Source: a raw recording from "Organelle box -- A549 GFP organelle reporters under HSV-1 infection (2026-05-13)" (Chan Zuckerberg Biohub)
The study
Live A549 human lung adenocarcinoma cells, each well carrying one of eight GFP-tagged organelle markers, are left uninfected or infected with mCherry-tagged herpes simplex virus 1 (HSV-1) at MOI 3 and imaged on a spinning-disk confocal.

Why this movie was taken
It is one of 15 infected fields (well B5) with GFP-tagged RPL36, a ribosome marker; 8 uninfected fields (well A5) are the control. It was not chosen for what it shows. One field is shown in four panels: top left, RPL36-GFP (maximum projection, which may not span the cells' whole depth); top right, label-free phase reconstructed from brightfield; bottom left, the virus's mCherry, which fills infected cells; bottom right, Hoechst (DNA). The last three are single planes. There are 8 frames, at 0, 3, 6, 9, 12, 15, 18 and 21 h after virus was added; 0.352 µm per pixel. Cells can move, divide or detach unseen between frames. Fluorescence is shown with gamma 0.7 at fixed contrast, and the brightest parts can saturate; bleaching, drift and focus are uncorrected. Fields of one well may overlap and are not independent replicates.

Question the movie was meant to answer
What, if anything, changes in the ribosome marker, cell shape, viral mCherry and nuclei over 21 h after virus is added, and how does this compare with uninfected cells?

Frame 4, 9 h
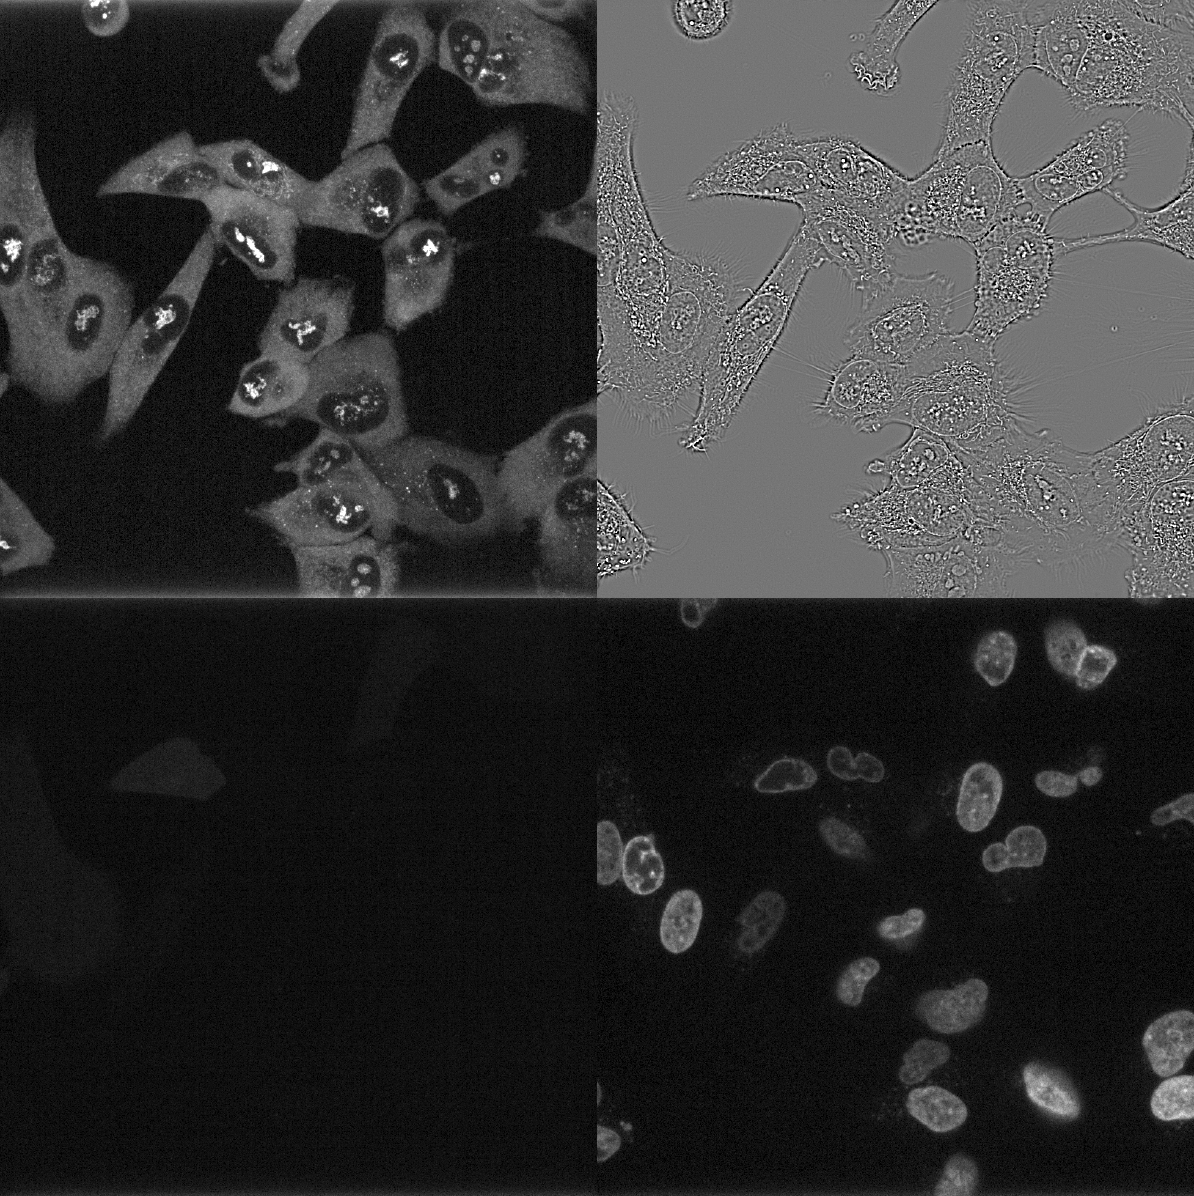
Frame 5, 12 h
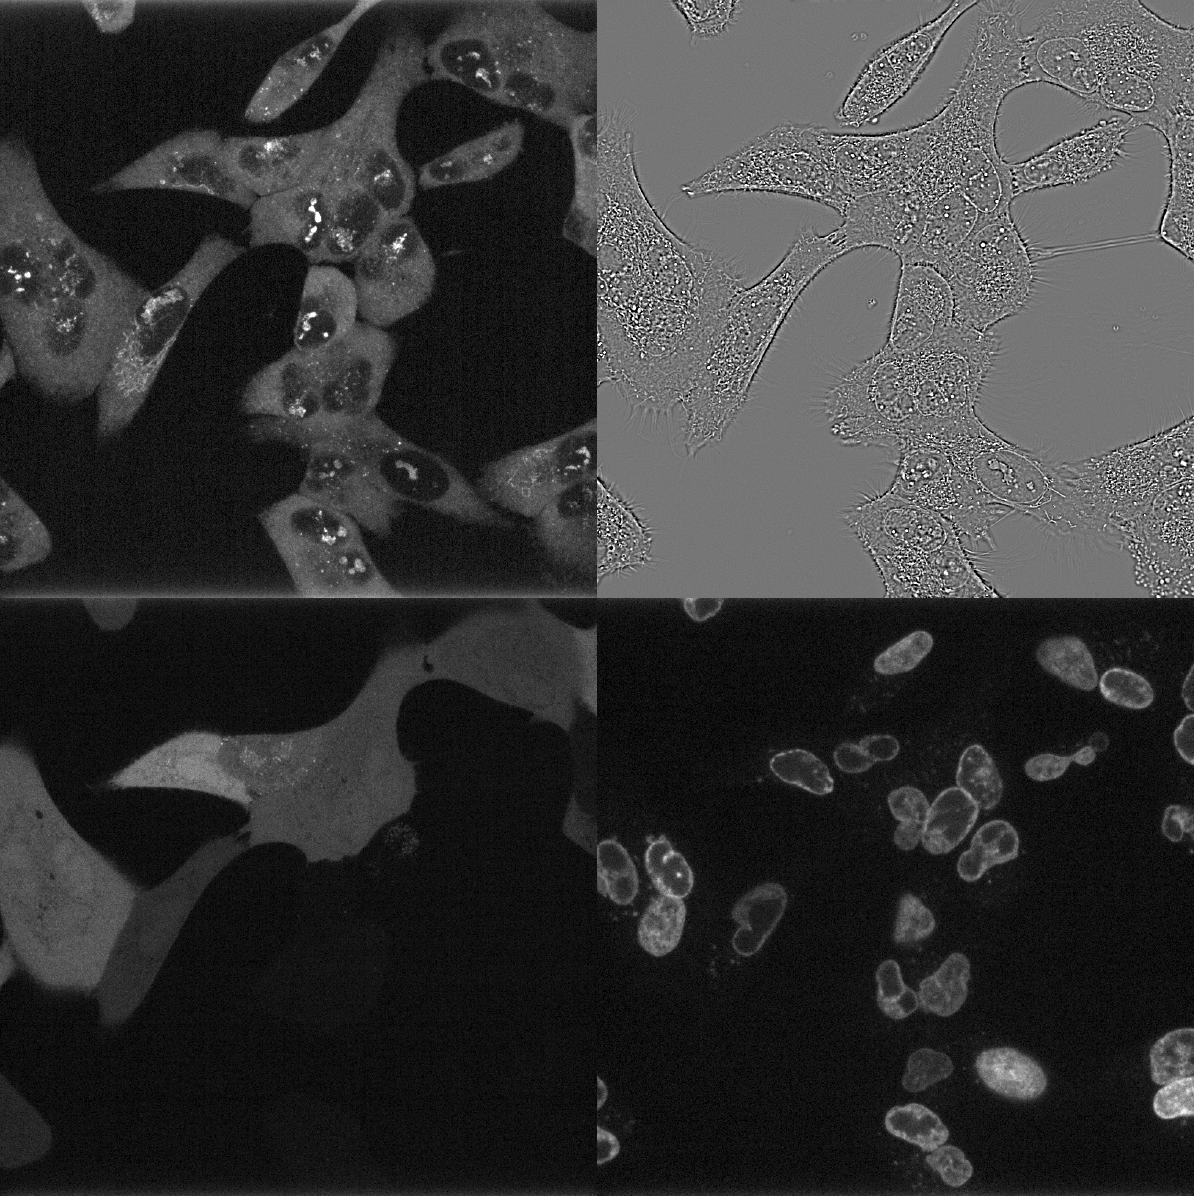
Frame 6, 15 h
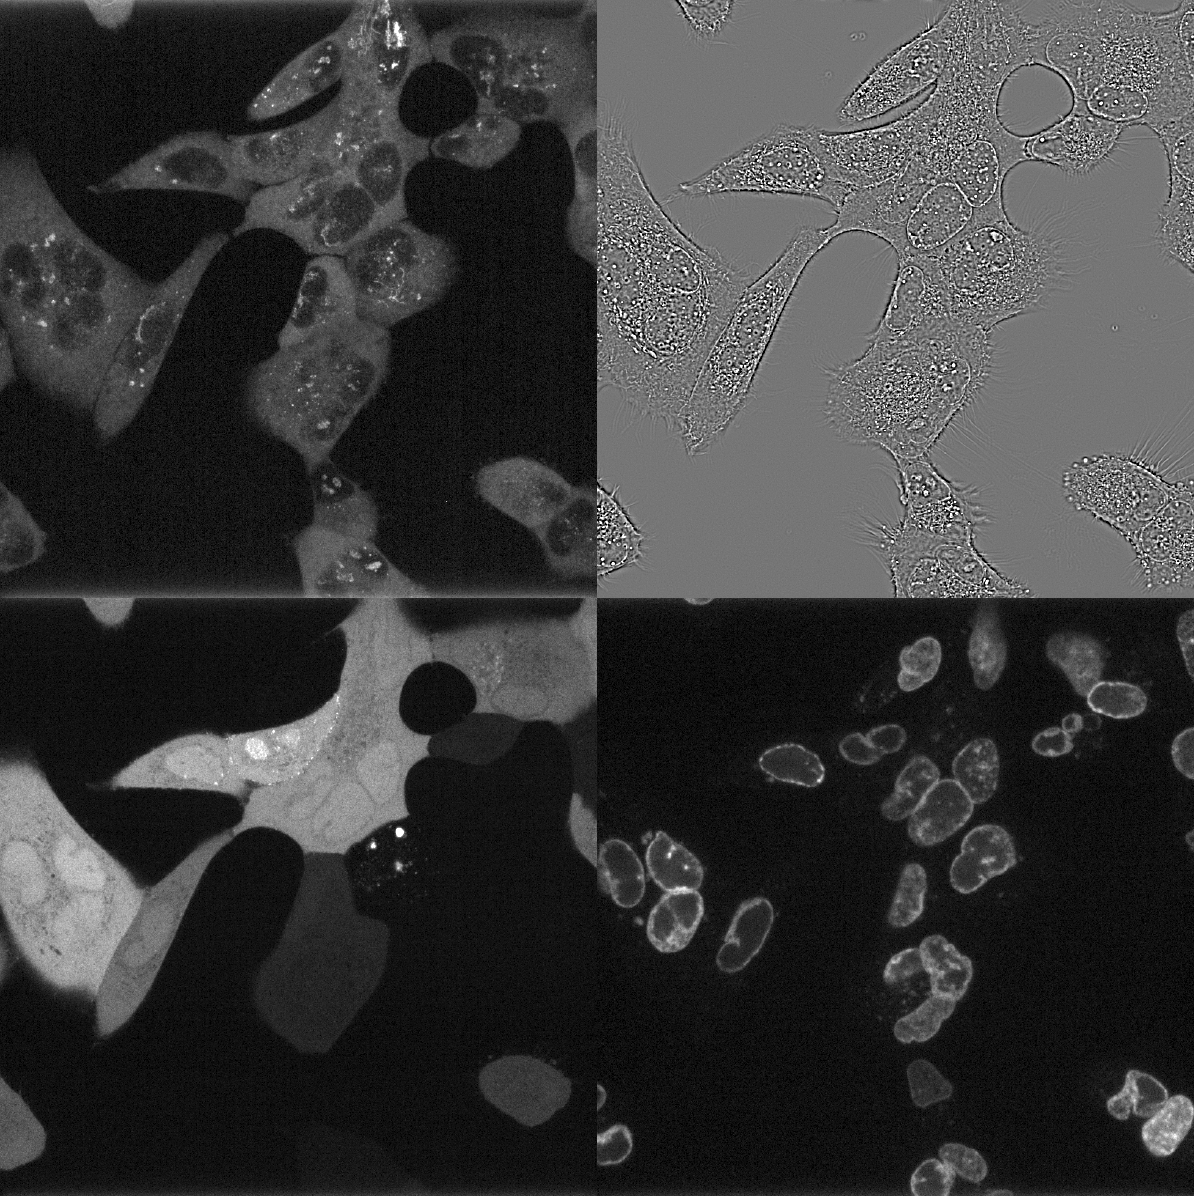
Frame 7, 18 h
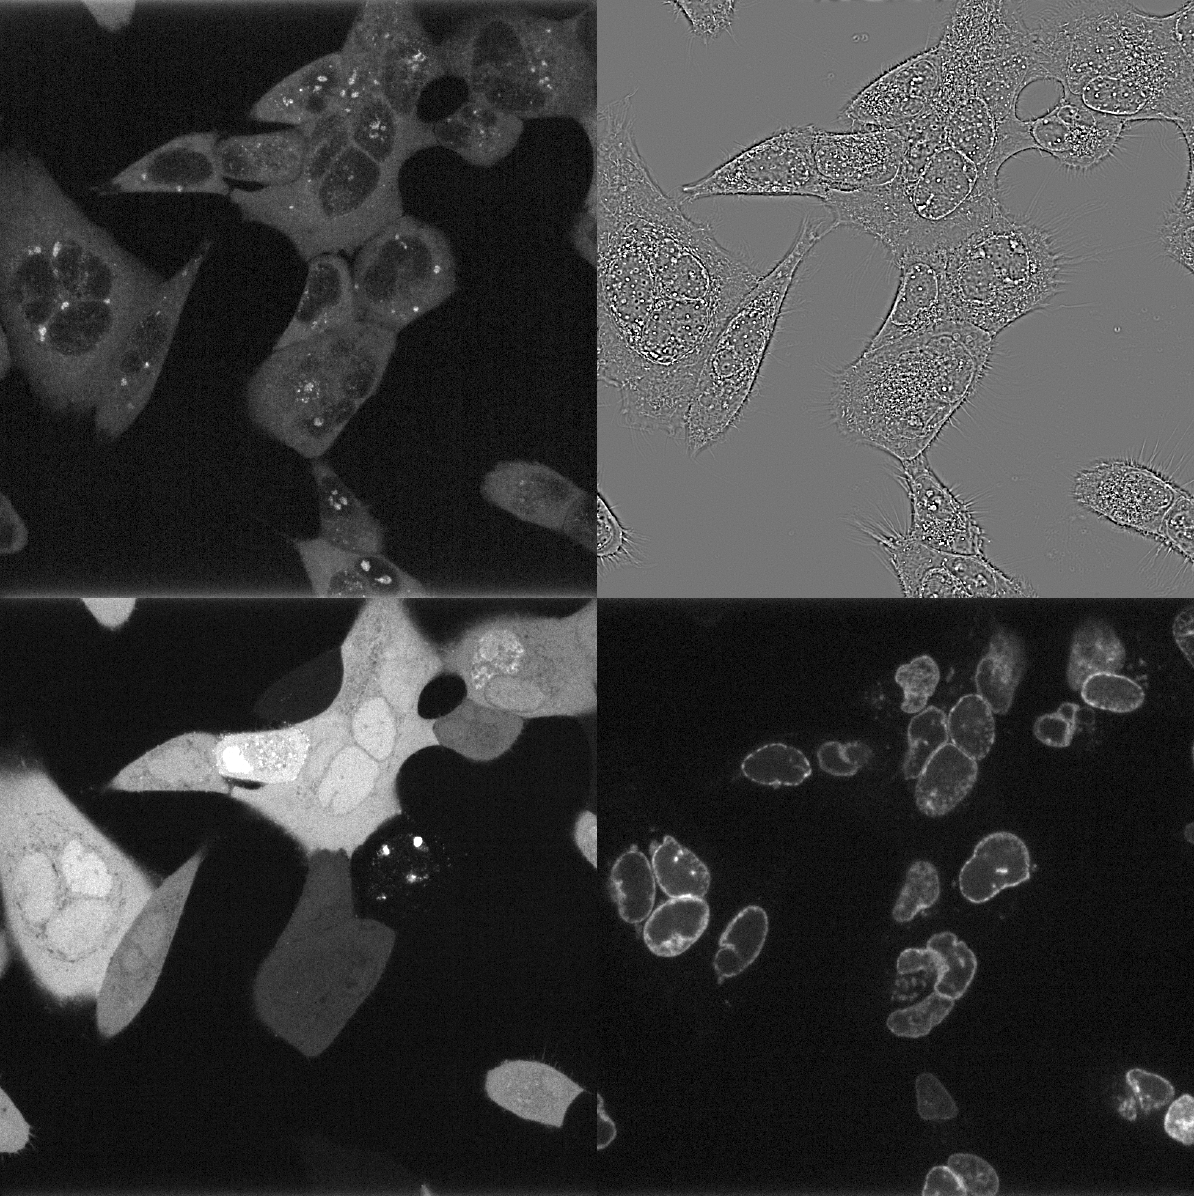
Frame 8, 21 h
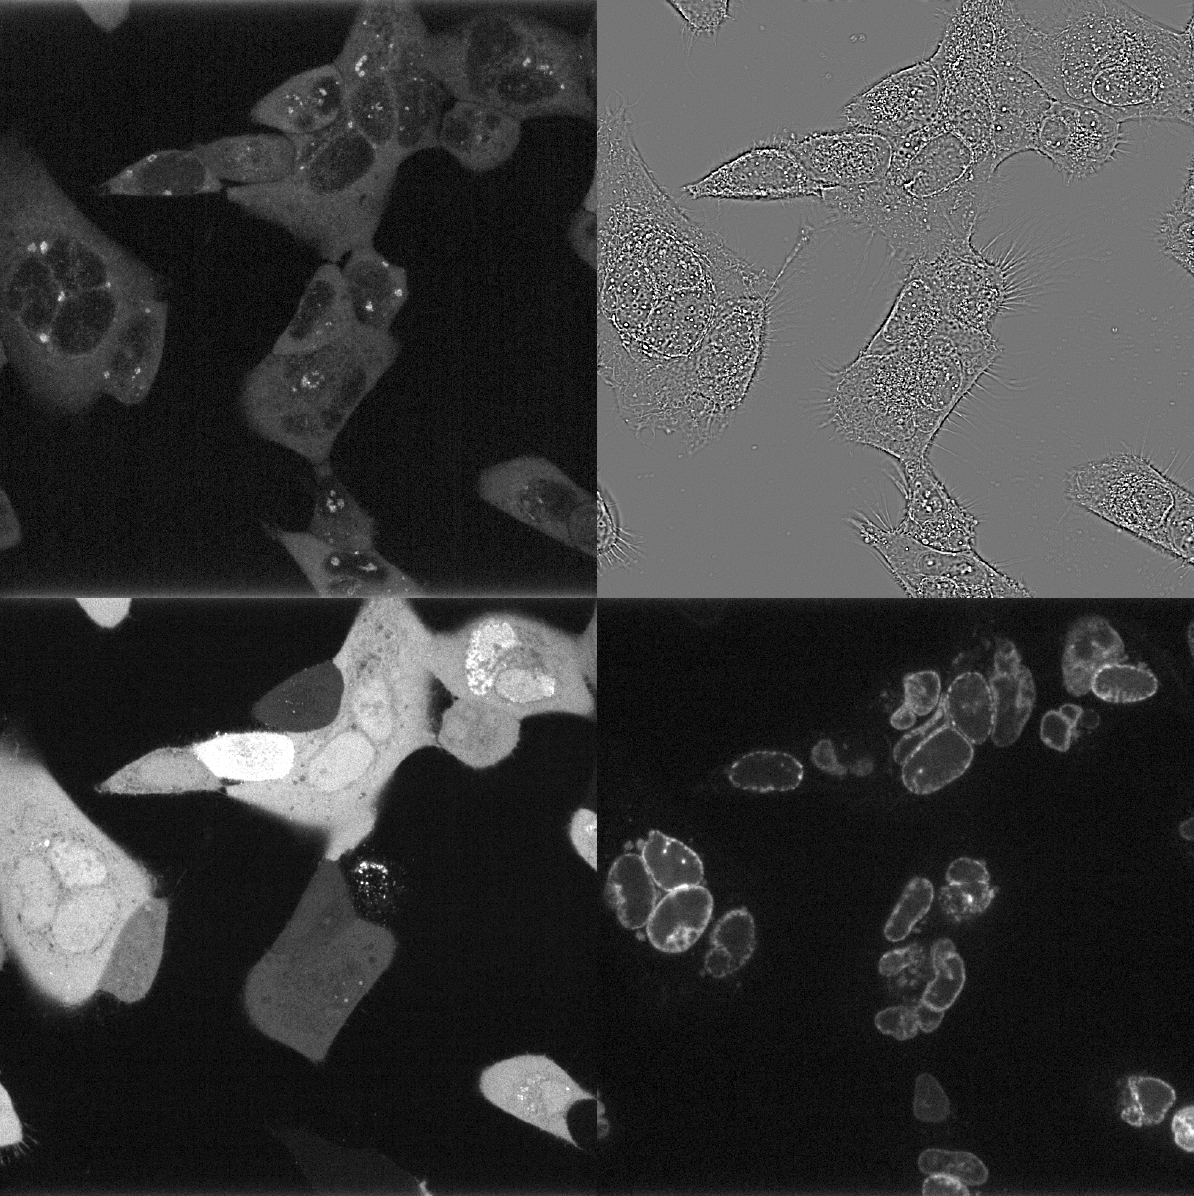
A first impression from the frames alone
Nuclear mCherry foci coarsen and then scatter in a cell that never fills with reporter. Seen: fine mCherry granules lie over the cleared nucleus at 12 h, a few large bright foci replace them at 15-18 h, and many fine puncta fill a shrunken, clumped nucleus at 21 h. Diffuse mCherry stays near background, although chromatin forms a rim and the nucleolus disappears. Inference: reporter may be confined to viral assemblies or condensates that merge and later disperse, in an infection that is stalled or expressing abnormally; aggregation or dying-cell autofluorescence are alternatives. Either way, the whole-cell mCherry level misses this cell's state.

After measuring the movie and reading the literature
Viral spots form in a nearly unfilled nucleus
In one herpes-infected cell the red viral label gathers as grains and then large clumps inside the nucleus while almost none fills the rest of the cell, possibly because the label is joined to a virus-shell protein that is known to clump this way, though what the label is joined to was not tested.

What was not tested comes first: nothing here identifies the tagged protein, and merging and dispersal of foci cannot be tested with a single mCherry plane every 3 h. The finding is 1 cell in 1 well.

HSV-1 builds its capsids in the nucleus while host chromatin is pushed to the rim. In this cell mCherry appears there as fine granules at 12 h, as a few large foci at 15-18 h, and as many puncta in a collapsed nucleus at 21 h; none is visible at 9 h. With masks taken from Hoechst, focus signal goes 8.7k, 141k, 216k, 174k, the last three being lower bounds, while diffuse nuclear signal is 5.5-19.2 units against 99-556 in the adjoining syncytium. The low pool is not zero, and neighbour haze may contribute. The large foci match phase-dense material at 15-21 h (p=0.004 or less) but the 12 h granules do not (p=0.68), and GFP is not raised at them.

In 373 infected nucleus-frames at 12-21 h, 5 had more than 30% of nuclear mCherry in foci: 3 are this cell, and 2 are edge overlap with bright neighbours. None of 240 uninfected nucleus-frames did. So the foci-without-fill state is confirmed for one cell; B5_14 has a weak partial case. Nuclear granules or foci in cells that do fill occur in all three other infected movies, including a B5_9 syncytium with grainy and focal nuclei side by side. Yet only 6 of 170 bright-filled nucleus-frames have spots above three times the diffuse level, which speaks against foci being a prominent feature of every infected cell. Bright diffuse signal may hide some.

The best explanation, inferred at about 65%, is a capsid-associated mCherry such as a VP26 fusion assembling and then aggregating. Published tagged VP26 passes from single to grainy to aggregated nuclei, and VP26-mCherry capsids gather in chromatin-empty regions. A mixed stock (about 17%) would explain puncta-only cells and remains open. Non-specific aggregation, autofluorescence and material from the neighbour are less likely but not excluded.

The first reader was right on the sequence and on whole-cell mCherry missing this cell. Merging and later dispersal are unproved: the three-focus triangle persists from 15 to 18 h, and the nucleus shrinks before the last frame. Peaks outside the nucleus (19, 7 and 12 at 15-21 h) show that the pattern is not purely nuclear. A stalled infection is less likely than a late one, but viral expression was not measured.

What remains is modest: one striking example of a known kind of pattern, and a reason to score nuclear foci apart from total reporter.

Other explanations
1) Mixed stock or variant genome: some genomes make free mCherry, others a tagged structural protein, and this cell got mainly the latter (about 17%). For: most filled nuclei lack strong foci, this cell lacks fill. Against: no sequence or second marker; in B5_9 both forms rise in one syncytium, which co-infection could also give. 2) Non-specific aggregation of mCherry, or reporter trapped in a dying nucleus (about 11%). For: phase-dense bodies; collapse at 21 h; higher Hoechst at foci at 15-18 h. Against: starts at 12 h in a spread cell; 164 of 170 much brighter nucleus-frames lack strong spots. 3) Dying-cell autofluorescence or debris (about 4%). Against: no GFP rise; 0 of 240 uninfected nucleus-frames in a check, though few of those cells are dying; a rounded B5_7 cell has only faint specks at 21 h. 4) Material taken up from, or overlying from, the adjoining syncytium (about 3%). For: B5_14's partial case also touches a bright cell. Against: spots follow the Hoechst outline; single plane, so not excluded. 5) Display or optical artefact (under 1%). A stalled infection is less likely than a late one, but expression was not measured.

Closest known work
Nearest, opened: PMC3432071, tagged HSV-1 VP26. Same: nuclei classed none, single, grainy, aggregate; aggregates increase with time and depend on tag and cell line; cytoplasmic capsid dots; likened to assemblons. Differs: mainly Vero cells, known constructs, fixed time points in the passages read. It cites de Oliveira 2008 on live HSV-1 compartment dynamics, not opened, which may already show such a sequence live. PMC8673650 (opened): live Vero cells, HSV-1 VP26-mCherry with Hoechst; capsids concentrate in chromatin-empty regions; it studies single-capsid motion, not large foci. PMC6570482 (opened): cell-to-cell variability including abortive infection; no structural foci in the passages read. PMC7343190 (not opened, abstract opening): late adenovirus nuclear compartment, another virus. Left as new: only following one A549 cell whose foci appear with 2-6% of its neighbour's diffuse level.

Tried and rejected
Hand ellipses in checks were misplaced, especially at 15 h, and a check and 18 masks merged with neighbours; a check replaces their values except syncytium levels and saturation counts. My earlier 97-99% share for the top three foci used those ellipses and is withdrawn. A check uses a low threshold that counts texture in filled nuclei, so its filled-nucleus counts (0 of 364 uninfected nucleus-frames over all times) are upper estimates; the stricter a check found foci above 3 times diffuse in 6 of 170 filled nucleus-frames. Both found the focal cell. My claim of 'dozens' of puncta at 21 h is now 43 peaks. Two high-ranking hits were edge overlap. The B5_7 candidate at 21 h is a rounded dying cell. mCherry and Hoechst are single planes, so changes of plane could produce the apparent merging or scattering; GFP is a maximum projection, so GFP and phase comparisons at foci are approximate. Gamma and size reduction cannot create foci of this contrast, but saturation hides the true peaks.

